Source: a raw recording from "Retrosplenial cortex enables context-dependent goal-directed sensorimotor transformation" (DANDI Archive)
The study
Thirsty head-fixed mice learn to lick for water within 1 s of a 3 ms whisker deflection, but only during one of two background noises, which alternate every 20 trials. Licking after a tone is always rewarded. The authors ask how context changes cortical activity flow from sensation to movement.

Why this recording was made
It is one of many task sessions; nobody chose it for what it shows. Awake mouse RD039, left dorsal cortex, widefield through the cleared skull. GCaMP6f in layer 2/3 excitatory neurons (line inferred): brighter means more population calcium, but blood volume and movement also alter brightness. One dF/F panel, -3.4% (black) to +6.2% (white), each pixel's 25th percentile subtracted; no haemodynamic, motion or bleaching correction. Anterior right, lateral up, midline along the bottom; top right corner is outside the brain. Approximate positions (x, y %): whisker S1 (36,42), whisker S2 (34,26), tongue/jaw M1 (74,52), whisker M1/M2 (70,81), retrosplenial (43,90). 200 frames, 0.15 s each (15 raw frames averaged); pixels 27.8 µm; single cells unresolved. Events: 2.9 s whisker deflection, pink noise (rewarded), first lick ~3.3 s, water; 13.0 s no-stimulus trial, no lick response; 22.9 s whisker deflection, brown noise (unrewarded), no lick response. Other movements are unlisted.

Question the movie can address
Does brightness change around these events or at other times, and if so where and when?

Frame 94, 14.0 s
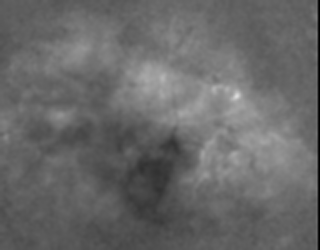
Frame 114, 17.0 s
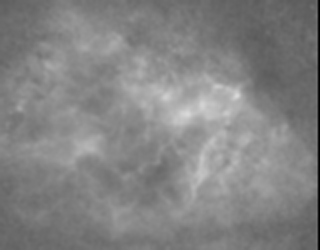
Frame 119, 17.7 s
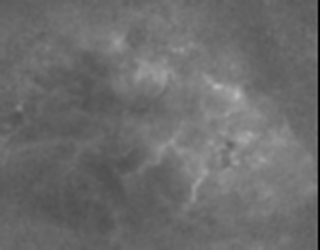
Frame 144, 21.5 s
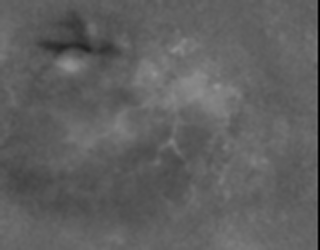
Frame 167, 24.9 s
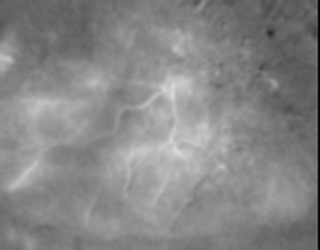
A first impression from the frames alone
Unlisted two-focus auditory burst, possibly the pink-to-brown noise switch. Seen: two separate foci rise from 19.3 s, reach or approach the display limit at 19.5 s and fade by about 20.4 s. They are among the strongest focal events and match no listed event. Known: the background noise must change between 2.9 s (pink) and 22.9 s (brown), and sounds can activate more than one auditory field. Inference: a context-switch response in cortex. The true switch time is not given, and another sound or a spontaneous event would look the same.

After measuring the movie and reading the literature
Auditory cortex flashes near an expected noise switch
Once in this 30 s clip, between trials whose background noises differ, a roughly 2 mm patch over the mouse's auditory cortex lights up for under a second and then darkens; the source paper already reports a fast auditory-cortex response to the noise switch, but the switch time in this clip is not given.

The decisive test is missing: no switch time is recorded, so the cause of this single event (1 of 1 in this clip, 0 in five others) is inferred.

What is seen is solid. Between trials, a patch of left posterolateral cortex about 2.3 mm wide, around the approximate auditory site, rises mainly between the 19.35 and 19.5 s frames to at least 6% dF/F posteriorly and 5.5% anteriorly, and fades by about 20.4 s. Its local rise is 3.3%, with the next largest in the clip 1.27%. A search at any position ranks it first of all focal rises in six clips, though only 1.4-fold above the next. The image is stable and no frames repeat. Averaging blurs its onset and clipping hides its peak, but neither could create it.

The 'two foci' are bright parts of one patch, 1.33 mm apart, with 3 to 4% between them. Adjacent auditory fields could explain this, but the valley also holds a line that later darkens, so vessel shading may contribute.

The patch then darkens in a branched pattern, about 1.5 s after its peak. Absorption by extra blood is the likely cause, a recognised problem of widefield fluorescence. The darkest spot falls to -2.9%, but the whole patch only to -0.85%, less than in the general dimming at 7.65 s. Blood volume was not measured.

The noise must change between the 2.9 s pink and 22.9 s brown trials, and the burst falls inside an inter-trial interval. The source paper reports auditory-cortex activation within 100 ms of transitions, apparently plotted in Figure 3-figure supplement 5A. I put the switch explanation at 82%.

Several measurements do not help it. None of four tones gave a clear focal rise at this position, so these clips do not confirm it as auditory, although three tones were in other mice and the fourth has three frames. The retrosplenial rise is ordinary, and anterior sensorimotor brightness falls at the same time, so behaviour may have changed. A smaller local rise occurs at the no-stimulus trial at 13.05 s. The five other clips are not described as containing switches, so their lack of bursts is expected and is not a replication.

The observation is confirmed. The reading is probably right but untested, and it would be one example of what the authors already averaged and reported. Interest is low.

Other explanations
(1) Another unlisted sound: about 9%. Would give the same patch; only a log or audio excludes it. (2) Spontaneous or movement-related activation: about 8%. For: anterior sensorimotor falls 1.51% at the same moment (1.5th percentile), and tongue/jaw S1 falls from 18.45 s, so behaviour may change. Against: no event like it at this site in six clips. (3) Artefact or blood for the bright phase: about 1%. It rises in about 0.15-0.3 s, without image shift; largest rise over this patch in the one GFP clip is 0.39%. Two-peak shape: adjacent auditory fields (about 60%) or one response partly divided by an overlying vessel (about 40%); the later dark line lies in the valley. Neither is tested.

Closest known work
PMC13313688 (opened) is nearest: same task and dataset, auditory-cortex activation at context transition. Left over here: one probable single-trial example, two peaks, and a later dip, none shown to be new. PMC4770424 (opened): at least six mouse auditory fields; supports multiple peaks, but with tones and flavoprotein imaging. PMC12119086 (opened): haemodynamic occlusion is well recognised in widefield imaging; vessel-linked GFP changes, including drops to visual stimuli, measured in V1 and ACC. PMC10412650 (not opened; abstract): auditory adaptation after a change in background contrast. PMC12630032 (not opened; abstract): widefield onset maps in mouse auditory cortex.

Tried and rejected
Motion or repeated frames: rejected. Template match: its 0.98 fit to its own frames is circular and not used; replaced by a position-free search. Tones as an auditory localiser: failed, 0 of 4 clear focal rises. RSC rise as a signature of W+ to W-: ordinary. A small local rise at 13.05 s (1.27%, of which 0.53% is a true rise of the patch) falls at a no-stimulus trial, so modest patch changes do occur without a listed sound. Vessel shading as sole cause of the two peaks: not established. Processing: the 15-frame (0.15 s) average blurs onset and rules out a 100 ms latency test; clipping truncates the peak; per-pixel 25th-percentile subtraction shifts baselines but cannot make a transient; 0.8 px smoothing cannot make a 2.3 mm patch; a 30 s excerpt with one event gives no rate.

